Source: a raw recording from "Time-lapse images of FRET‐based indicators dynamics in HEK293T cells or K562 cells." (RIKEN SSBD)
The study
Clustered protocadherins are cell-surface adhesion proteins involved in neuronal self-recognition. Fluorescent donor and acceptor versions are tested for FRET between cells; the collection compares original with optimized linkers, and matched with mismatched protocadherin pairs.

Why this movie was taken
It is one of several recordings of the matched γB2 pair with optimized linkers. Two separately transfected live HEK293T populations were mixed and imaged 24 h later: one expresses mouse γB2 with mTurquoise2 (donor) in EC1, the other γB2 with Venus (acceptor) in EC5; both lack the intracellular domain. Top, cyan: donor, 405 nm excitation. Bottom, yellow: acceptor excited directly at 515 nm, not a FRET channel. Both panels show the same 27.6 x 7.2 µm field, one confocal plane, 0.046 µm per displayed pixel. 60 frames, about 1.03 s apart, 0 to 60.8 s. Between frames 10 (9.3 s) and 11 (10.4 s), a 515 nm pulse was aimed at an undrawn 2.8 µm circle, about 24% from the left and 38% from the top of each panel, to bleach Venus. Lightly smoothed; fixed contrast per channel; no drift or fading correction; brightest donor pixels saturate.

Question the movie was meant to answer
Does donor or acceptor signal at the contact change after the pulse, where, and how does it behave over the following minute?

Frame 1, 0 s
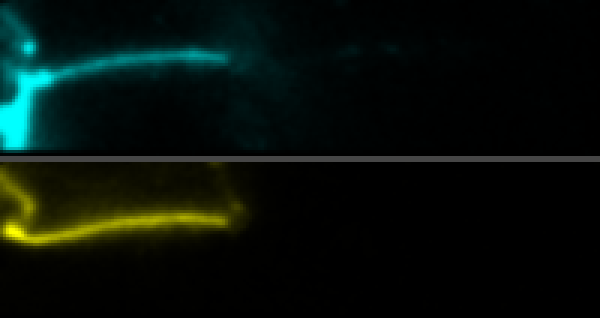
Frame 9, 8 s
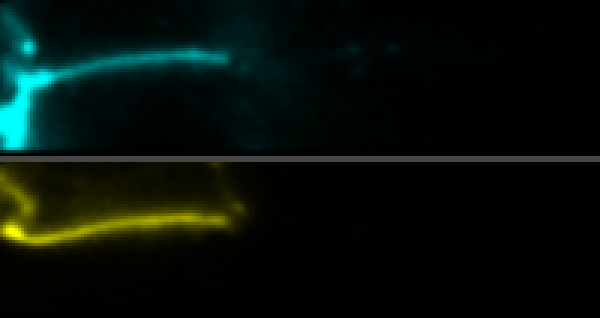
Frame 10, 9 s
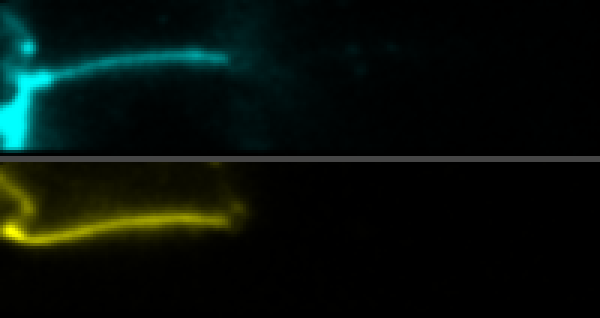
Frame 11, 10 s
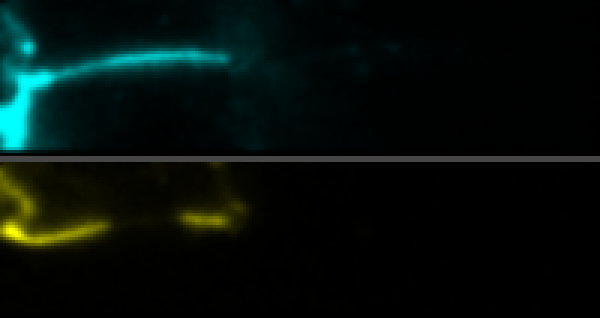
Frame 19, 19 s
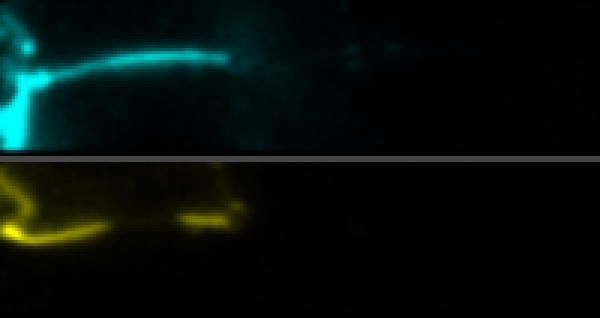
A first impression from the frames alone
The movie contains a slow acceptor titration alongside the abrupt one, which could reveal how many Venus acceptors quench each donor. The pulse removed about 90% of Venus and raised mTurquoise2 by about half. Routine imaging removed about 40% of flank Venus over the minute, and donor there rose by only about 10-20%. A strictly proportional release would predict roughly 20% in the flanks, before allowing for donor fading. A larger shortfall would be expected if each donor faces several acceptors in a lattice, because losing one would leave others to quench. A purely one-to-one pair should give a straight line. Donor fading could produce the same shortfall, so the present numbers do not decide between them. The roughly 1.6-fold rise corresponds to an apparent transfer efficiency of a little under 40%, as a minimum because some Venus remains.

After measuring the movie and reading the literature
Do protocadherin donors face more than one acceptor?
Slow fading of the yellow label cannot tell how many yellow partners quench each cyan protein, but at the edges of the bleached spot cyan recovered less than one-to-one pairing predicts, clearly in 3 of 4 movies with improved linkers and in neither of 2 with the original ones; the cause is untested.

First, what is missing or against the claim: no lifetime imaging, cis mutant, donor:acceptor ratio, z-stack or donor-only bleach was available, so acceptor number is untested. One of four optimized movies is not individually significant.

When γB2 protocadherins on two cells bind, the cyan donor is dimmed by the yellow acceptor. If each donor faces one acceptor, donor light rises in proportion to acceptor loss; if several share the quenching, early losses release little. The reader proposed reading this from slow Venus fading beside the bleached spot.

The raw numbers hold. Gap Venus fell to 9% and donor rose 1.56-fold, efficiency near 38%. Flank Venus fell to 66% and donor rose about 12%. Donor fading does not explain the shortfall here: already unquenched gap donors rose 6%. But the slow titration fails. One and endless acceptors predict 1.138 and 1.107, whereas corrected flank rises across four optimized movies run from 0.99 to 1.21, three below forecast and one above.

The bleach edges test the idea within seconds. Where 25-75% of Venus remained, donor rise was 0.61, 0.53, 0.71 and 0.63 of the straight-line value. Straight lines injected with each movie's own fluctuations exclude three of these; 190214_03 lies within its null. The donor edge lay inside the Venus edge at all six complete edges, though only four clearly so. Two original-linker movies gave 1.39 and 1.12 and no narrowing, from one edge each.

The cause is open. Tailless γB4 builds ordered arrays between HEK cells, and several acceptors would bend the curve, but the homogeneous many-acceptor model gives only 0.82-0.92. Optics could also do it: frames are single confocal planes, smoothed, enlarged and averaged over four frames. Symmetric blur, simulated, gives no bend or edge shift. Bleaching of out-of-focus Venus gives 0.86-0.89 at roughly the measured edge shape and larger bends only with wider edges or shallower gaps than seen; its parameters are assumed. Both causes together could reach the measured values, yet the optical part should also appear with original linkers and did not, on limited data. Unengaged donors plus donors with three or more acceptors fit best at most edges, a flexible model chosen afterwards.

The paper measures the mean change in the circle (27.4% optimized) and does not relate donor to local Venus or discuss acceptor number. Verdict: observation confirmed; the proposed slow titration fails; a fast non-linearity is seen in 3 of 4 optimized movies, cause untested. Graded whole-contact bleaching with donor lifetime and a cis-interface mutant would decide.

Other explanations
1. Several acceptors per engaged donor (cis/trans array): about 30%, possibly together with optics. For: one-acceptor pairing is a straight line whatever fraction is bound, and N=1 fits worst at all six optimized edges; tailless γB4 forms ordered arrays in HEK cells. Against: a homogeneous model is too weak; the original-linker ratios (1.39, 1.12) lie above even its 0.90 forecast, though within about 2 SD; no lifetime, cis mutant or donor:acceptor ratio.
2. Out-of-focus bleaching at the edge, main or partial cause: about 60%. For: needs no biology; donor edges are clearly sharper at three of six edges. Against: simulated size too small at the measured edge widths, and absent in the original-linker movies on the same microscope and dates (inward shift -1.3±0.8, -0.6±1.2 px).
3. Donor fading behind the slow shortfall: rejected in the main movie; possible in 190214_09 (gap 0.896, haze 0.898).
4. Mobile Venus broadening its edge: unlikely; main gap Venus 0.093, 0.098, then 0.082 over 50 s.
5. Efficiency differing along the contact: no trend across the gap in optimized movies; outside the gap untestable.
6. Cyan photoactivation or Venus photoconversion adding donor signal at high dose: about 8%. Published photoactivation is 10-15% for CFP/Cerulean; against, the whole rise with original linkers is 17-21% and linear, and the paper reports no FRET in mismatched pairs.
7. Colour misregistration along the contact: rejected, both edges shift inward.
8. Clipping at 255 in two optimized movies acts in the opposite direction.

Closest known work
Nearest: PMC8593154 (opened): same assay, mean dequenching in the circle. Left as new: the dependence of donor rise on local Venus loss.
PMC11830823 (opened, passages): tailless γB4 forms an ordered zigzag array at HEK cell contacts; different isoform, electron tomography, no FRET.
PMC5106212 (opened, passages): γB2 structures, dimer-of-dimers and zipper models; no direct observation of oligomers on cells at that time.
PMC8160235 (opened, passages): acceptor bleaching plus lifetime for multi-protein complexes, three colours; no acceptor titration in passages read.
PMC3072413 (opened, passages): cyan photoactivation by yellow-excitation light, a rival.
PMC6338835 (opened, passages): photoswitching FRET; no acceptor titration found.
PMC2571114 (title and abstract opening only): corrected acceptor-bleaching analysis.
That one acceptor gives a line and several give a bend is established FRET theory from my own knowledge; searches 15, 22 and 30 found no open paper applying it to protocadherins.

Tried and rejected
Slow flank titration normalised by gap or haze: models not separated. Pre-pulse slopes: donor errors (0.0015-0.0022 per frame, main movie) too large. Haze as donor control is unreliable elsewhere (about -11% to +18% by the end). Edge fits on truncated contacts were ill-determined, so only complete edges were refitted. My first null SD for 190214_03 (0.06) was too small; injection gives 0.15. Symmetric blur rejected by simulation. Later windows (frames 13-26) keep the ratio at 0.46-0.76 in optimized movies and 1.02-2.21 in original ones, the highest from very few columns. The original-linker movies cannot exclude several acceptors, since that model predicts about 0.90 there with SD 0.14-0.24.

